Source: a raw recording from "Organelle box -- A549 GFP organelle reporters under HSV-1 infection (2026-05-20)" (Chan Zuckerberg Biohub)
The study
Live A549 human lung adenocarcinoma cells, each well carrying one GFP-tagged organelle marker, are left uninfected or given mCherry-tagged herpes simplex virus 1 (HSV-1) at MOI 3 and imaged on a spinning-disk confocal.

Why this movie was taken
It is one of 15 infected fields with this marker (9 uninfected control fields are in well A3), collected as a reference set and not chosen for what it shows; it may be uneventful. Top left: GFP-LAMP1 (lysosome marker), a maximum projection that may not span the whole cell depth. Top right: label-free phase, one plane. Bottom left: the virus's mCherry, which fills infected cells, one plane. Bottom right: Hoechst (DNA), one plane. Eight frames, at 0, 3, 6, 9, 12, 15, 18 and 21 h after virus addition; 0.349 µm per pixel. Cells can move, divide or detach unseen between frames. Fluorescence is shown with gamma 0.7 and fixed contrast, and the brightest parts can saturate. Bleaching, drift and focus are uncorrected. Fields of one well may overlap and are not independent replicates.

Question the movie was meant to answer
Do the LAMP1 signal, cell shape, nuclei and viral mCherry change over 21 h after virus addition, and if so when and in which cells?

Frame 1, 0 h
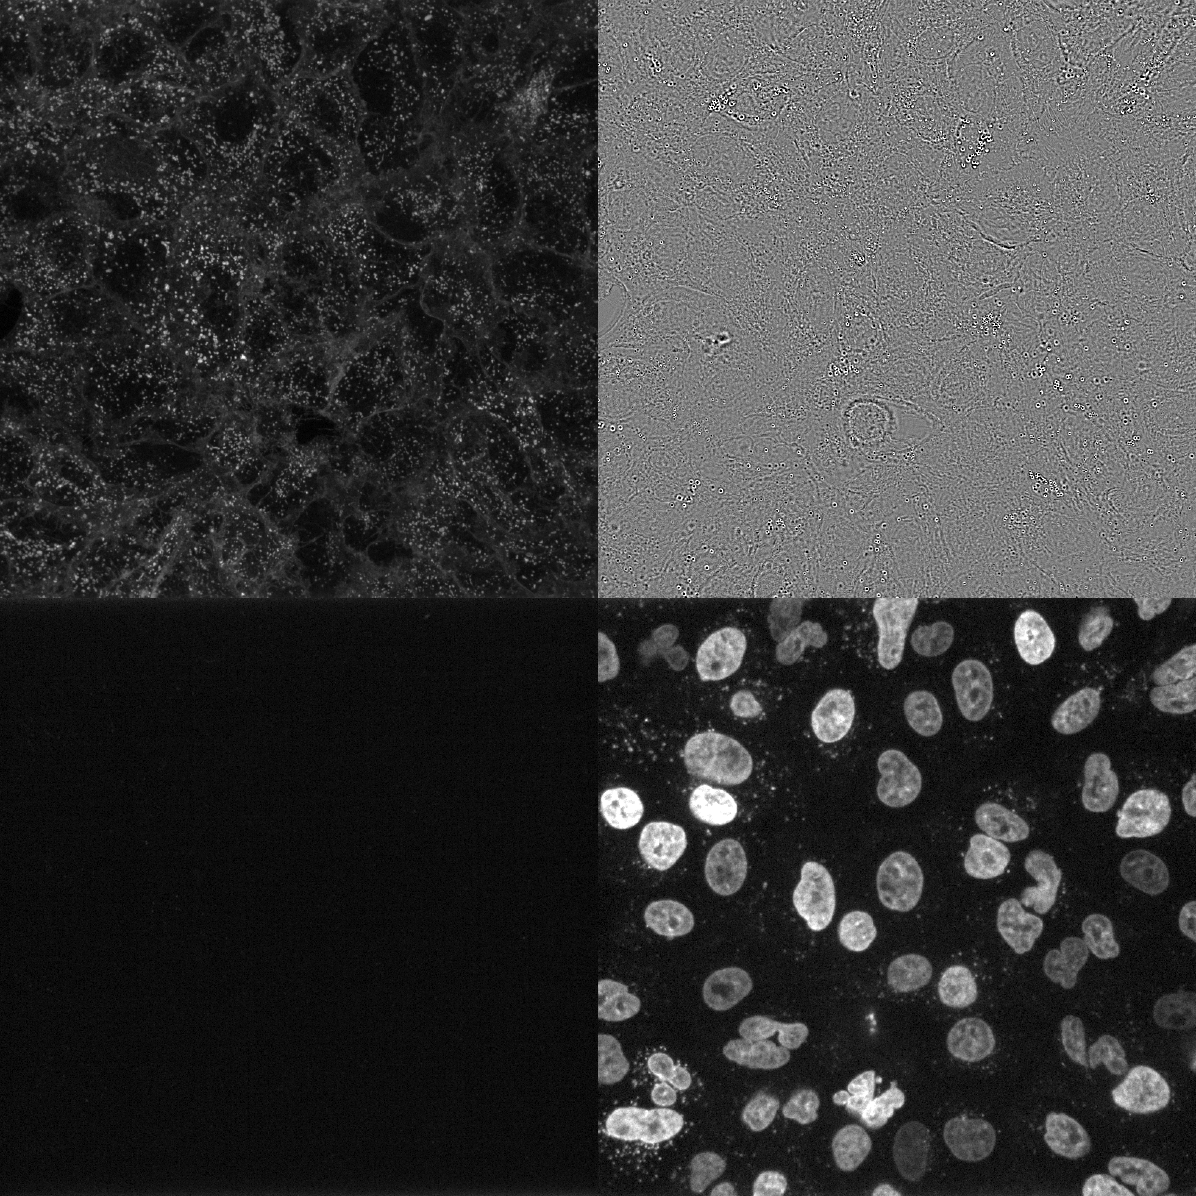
These A549 cells form a nearly confluent, flat epithelial sheet, and their lysosomes are about to be followed through an HSV-1 infection. LAMP1 is a heavily glycosylated membrane protein that travels through the Golgi, partly via the plasma membrane, to late endosomes and lysosomes, where cargo is degraded. Its GFP tag accordingly marks hundreds of separate puncta spread through the cytoplasm, plus a faint signal along cell borders that probably reflects the surface pool, while nuclei are left as dark gaps.

In other work, HSV-1 delivers its genome to the nucleus within the first hours, expresses genes in a cascade, replicates DNA in nuclear compartments that push host chromatin aside, and acquires its envelope on cytoplasmic membranes. The experiment asks whether lysosomes, nuclei and cell shape change with this programme.

At 0 h no cell shows viral mCherry, as expected before viral gene expression; this does not tell us which cells have taken up virus. Most nuclei are smooth ovals with textured chromatin and dark nucleoli. Several are already lobed or fragmented, so those shapes cannot be credited to infection. One rounded cell holds only small, bright DNA clumps in this plane, and could be mitotic or dying.

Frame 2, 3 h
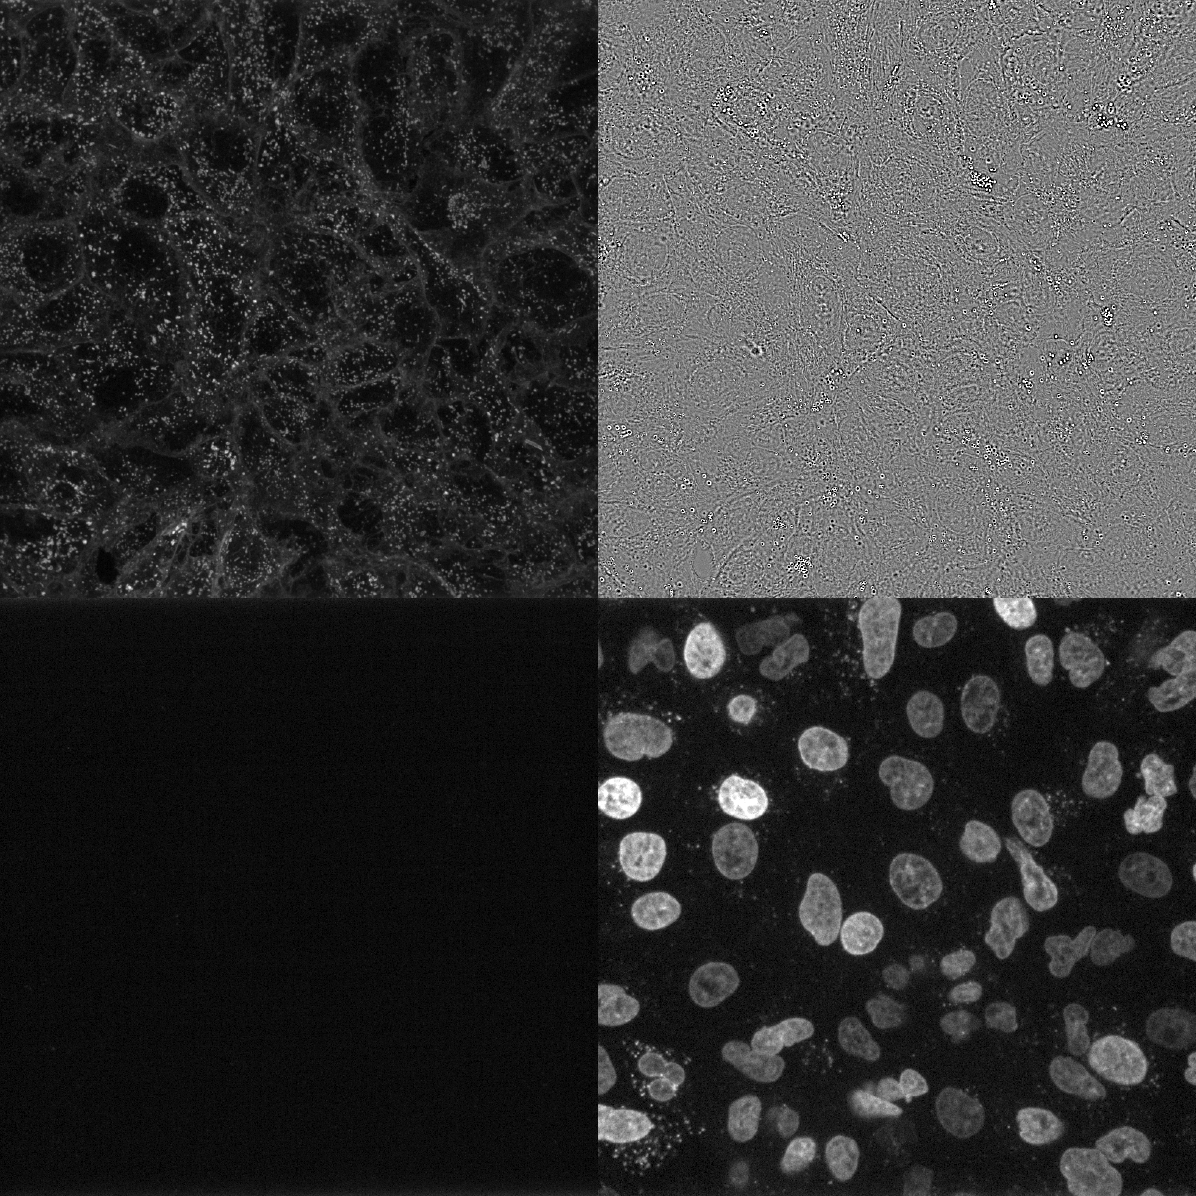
At 3 h the monolayer is still behaving like a growing, motile epithelium, with no visible infection response. No cell has detectable mCherry, so any early viral expression is below detection and infected cells cannot yet be picked out.

The rounded cell is gone, and about seven small, dim nuclei, some in pairs, now occupy its neighbourhood, where three larger nuclei lay before. Some are probably daughters of the rounded cell, which would fit mitosis better than death. That many would need every neighbour to have divided as well within three hours, so cells moving in, or nuclei entering the plane, may account for others. Elsewhere nuclei have shifted and some have changed outline, while most keep textured chromatin.

Lysosomes remain dispersed LAMP1 puncta, without general swelling or collapse around nuclei. One cell holds a compact LAMP1 cluster beside its nucleus, where Hoechst specks also gather; those specks may be dye trapped in acidic lysosomes, and similar ones were present at 0 h.

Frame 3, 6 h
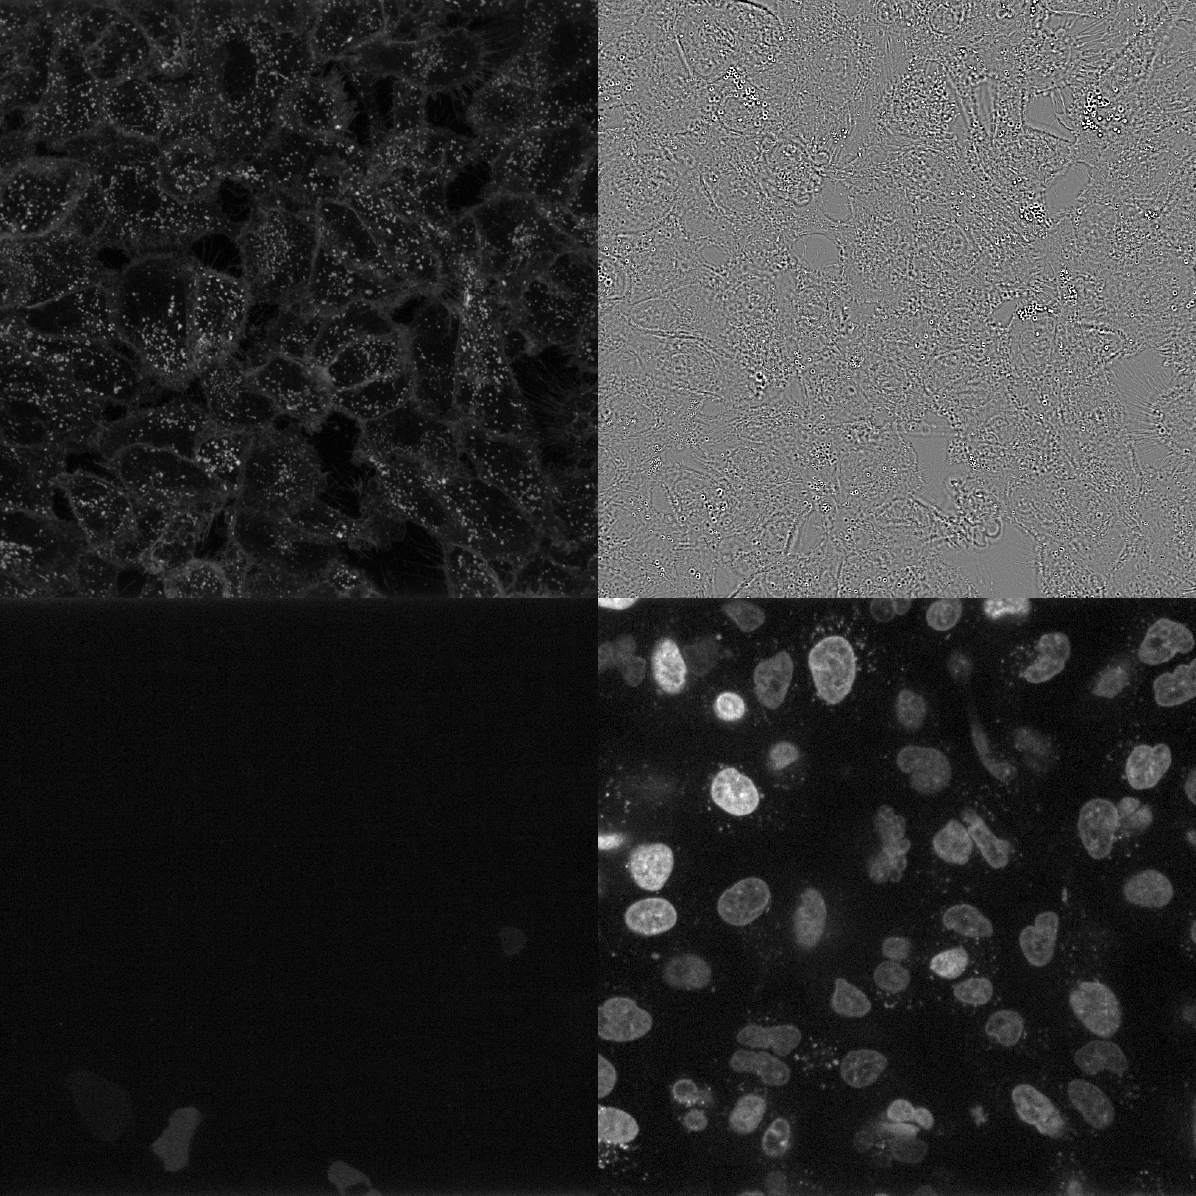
The infection has crossed the detection threshold by 6 h: four cells now carry distinct mCherry, two clearly and two more faintly, and two more at the field's edge are barely above background. Viral gene expression is therefore under way in a few cells. Their unequal signals probably reflect different genome doses or start times. One of the two brightest has a small nucleus with a dark interior zone, which could be an early replication compartment or just a nucleolus.

The sheet is also losing cohesion. Cells have pulled back from one another, opening bare gaps, still only about 2% of the field, crossed by thin fibres that LAMP1-GFP outlines, probably retraction fibres still anchored to the substrate. Many gaps border cells without mCherry. Uninfected fields do the opposite over the same hours, spreading and closing the gaps they started with, so imaging alone does not explain the retraction. They began sparser and in another well, though, so a well effect is not excluded; the retracting negative cells may be infected below detection or responding to neighbours.

Lysosomes stay punctate and dispersed, including in mCherry-positive cells, so no lysosomal redistribution accompanies this first expression.

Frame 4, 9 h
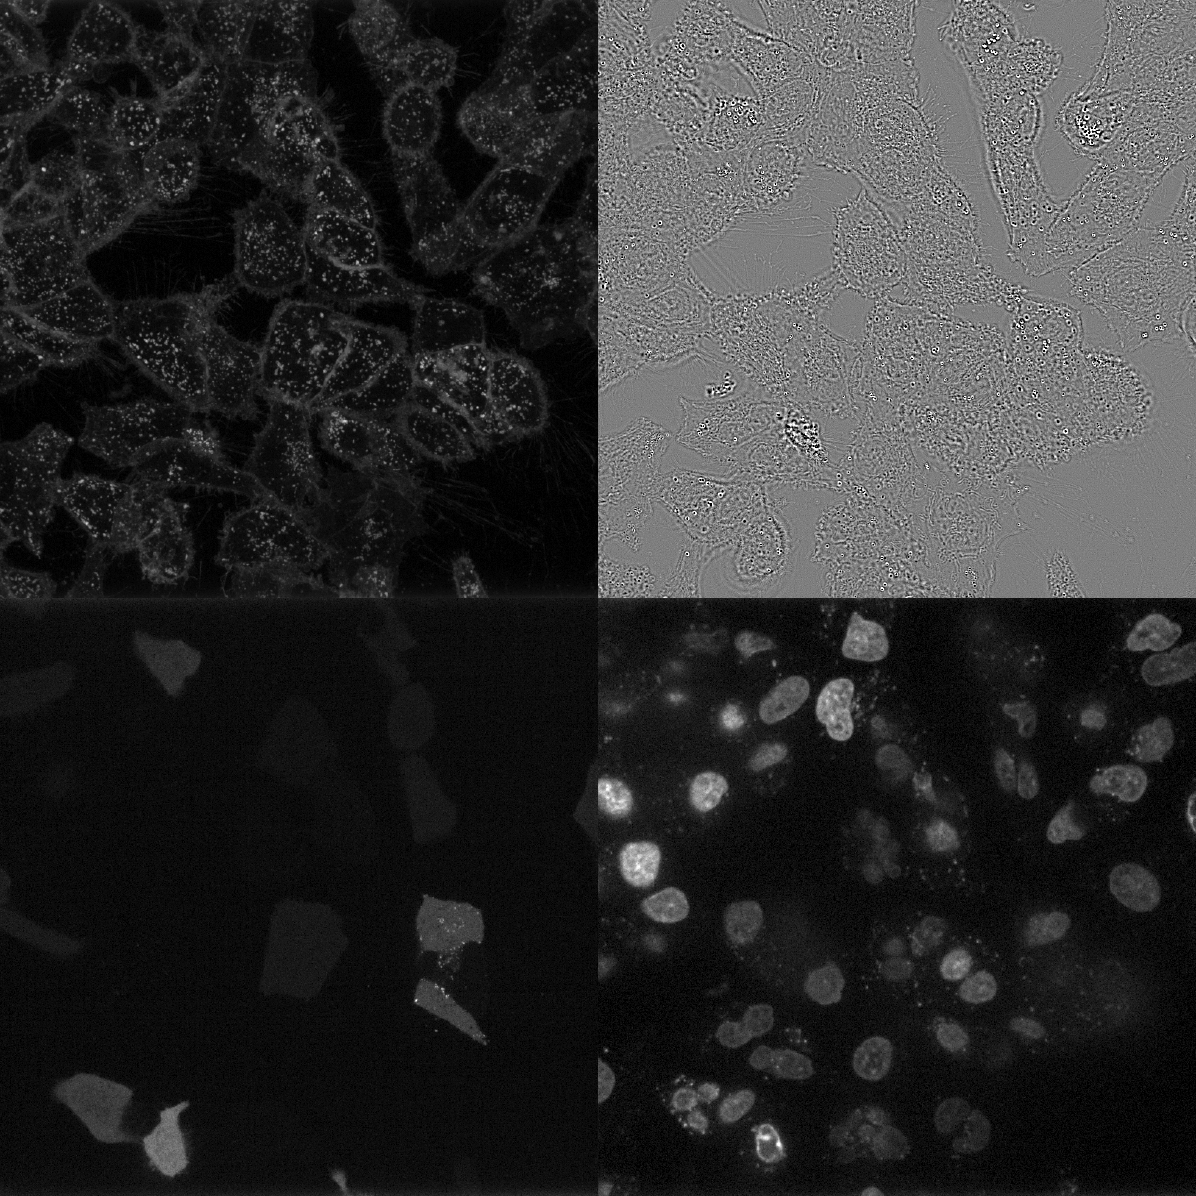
Infection has spread through the detectable population: about twenty cells now carry mCherry, several barely above background, while the bright pair seen earlier has strengthened. The new ones are probably slower-starting infections from the original inoculum, though early secondary spread cannot be excluded.

In the brightest cell, Hoechst-stained DNA now forms a bright rim around a dark interior. This favours a replication compartment displacing host chromatin over the nucleolus considered at 6 h; in other cells, expanding HSV-1 compartments push chromatin to the nuclear edge from about 4 to 8 h (PMC6832731). Early nuclear death could look similar.

The sheet has contracted into islands and cords, leaving about 17% of the field bare, with trailing retraction fibres, while uninfected fields go on spreading. One cord contains several newly mCherry-positive cells, so some of the retracting cells were probably infected below detection; other retracting cells remain negative. Many nuclei look smaller or blurred, which uninfected nuclei do not, partly because contracting cells may shift them out of the single plane.

Lysosomes remain separate puncta. Some look coarser and brighter, but also in cells without clear mCherry; thicker cells projected together could explain this.

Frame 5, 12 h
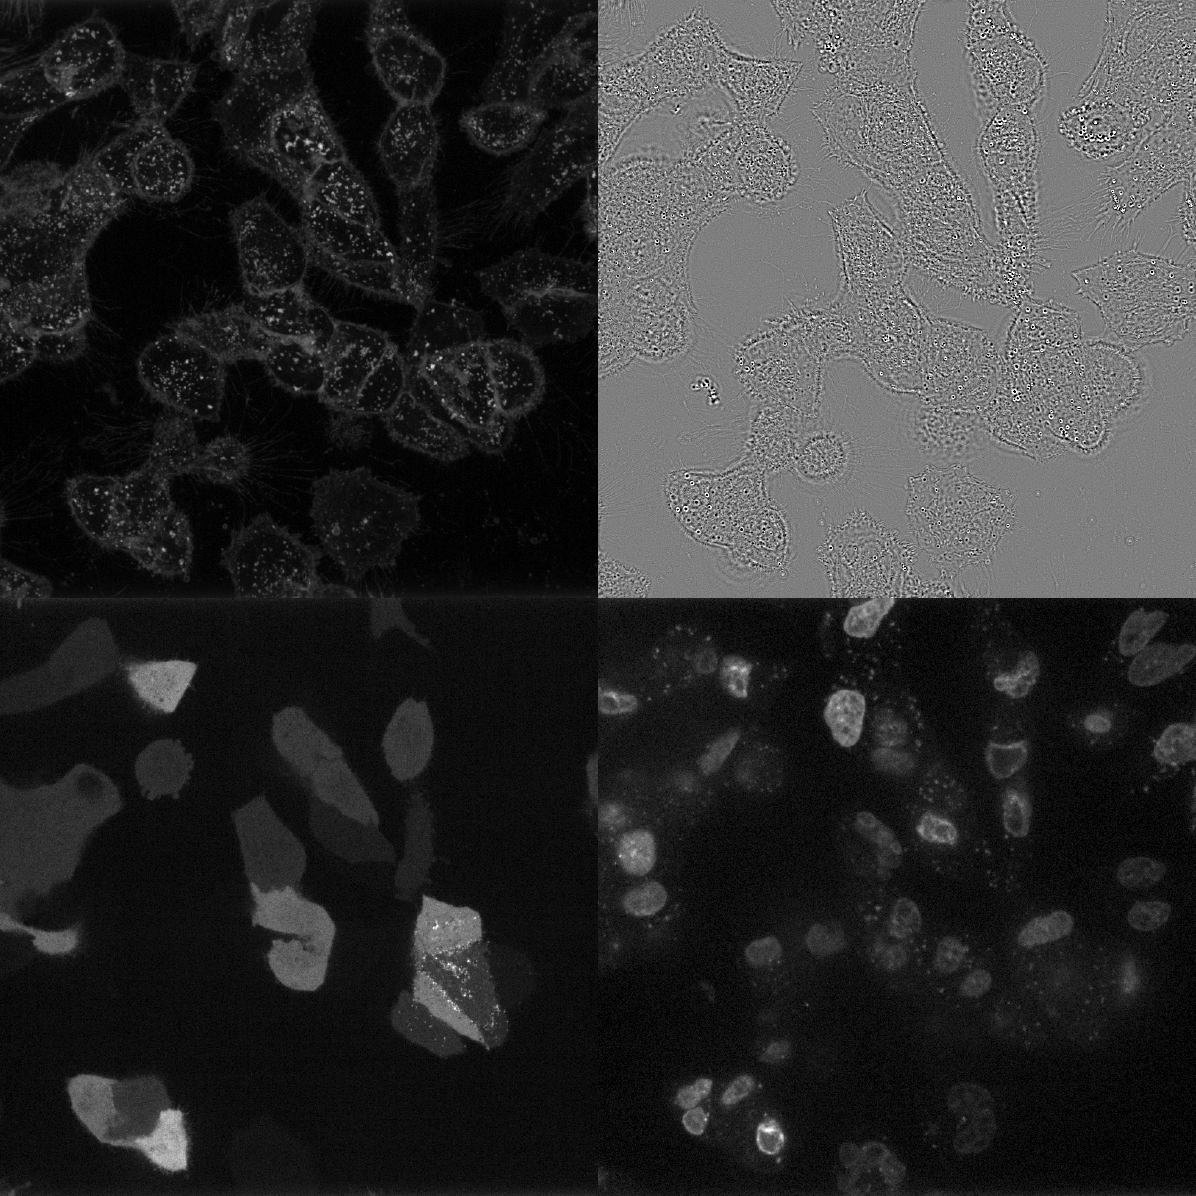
Viral gene expression is now ramping up across the islands: more than twenty cells carry mCherry, and many that were faint at 9 h are severalfold brighter. Their staggered levels still fit asynchronous infection.

Nuclear remodelling follows. Several mCherry-positive cells now have DNA marginalised around a dark interior, while some equally bright neighbours keep textured oval nuclei, so the stages vary. The first hollow-nucleus cell still retains its mCherry, favouring replication compartments over early death.

One cell held mCherry puncta at 9 h with little diffuse signal, and now has both. It may have taken up material from its two bright neighbours into endosomes or lysosomes before expressing mCherry itself; a match to individual LAMP1 puncta is not established.

The islands have narrowed further, and bare substrate has doubled to about a third of the field. A few mCherry-negative cells stay flat, but two others have rounded up, one beside a flat negative cell and one tethered by retraction fibres near the lower islands, so contraction is not confined to detectably infected cells. Lysosomes remain mostly separate puncta; coarse perinuclear LAMP1 bodies in one mCherry-positive cell were already forming at 9 h.

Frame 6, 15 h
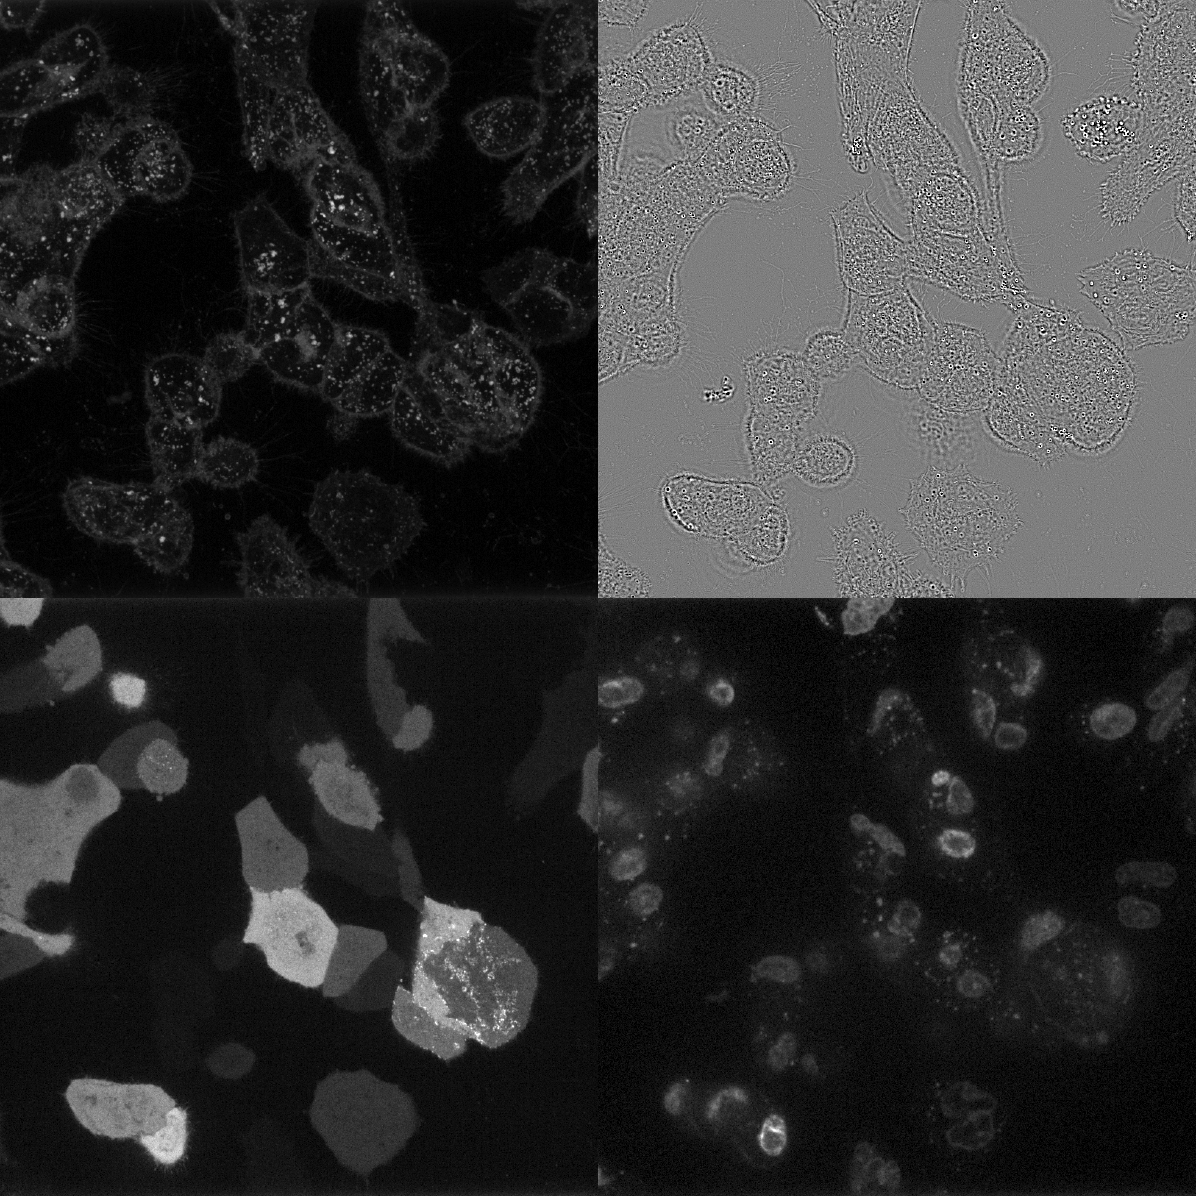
Infected cells now appear to be merging. Beside the two bright cells, the punctate mCherry cell and its faint neighbour share diffuse signal and puncta across one large rounded body, and the LAMP1-lined wall that stood between them at 12 h is no longer visible. HSV-1 glycoproteins on the cell surface mediate cell-to-cell fusion in other work (PMC8472851), so fusion is likely, although overlap could mimic part of it. The bright strips beside that body remain separate.

In the lower group, a dim cell now matches its brighter neighbour within one smooth outline. Here both signals rose, the dim one about fourfold, and their nuclei stay apart, so the dim cell may simply have caught up; fusion is not required.

Expression continues to spread: a flat cell below the islands becomes positive without contracting, and the rounded cell tethered near the lower islands, negative at 12 h, is now positive, supporting infection below detection there. The other rounded cell is still negative. One bright triangular cell has collapsed into a small sphere with a compact, rimmed nucleus.

LAMP1 bodies are coarser in two adjoining mCherry-positive cells. One has barely changed outline, so thickness alone explains this less well; lysosomes probably are enlarging or clustering there.

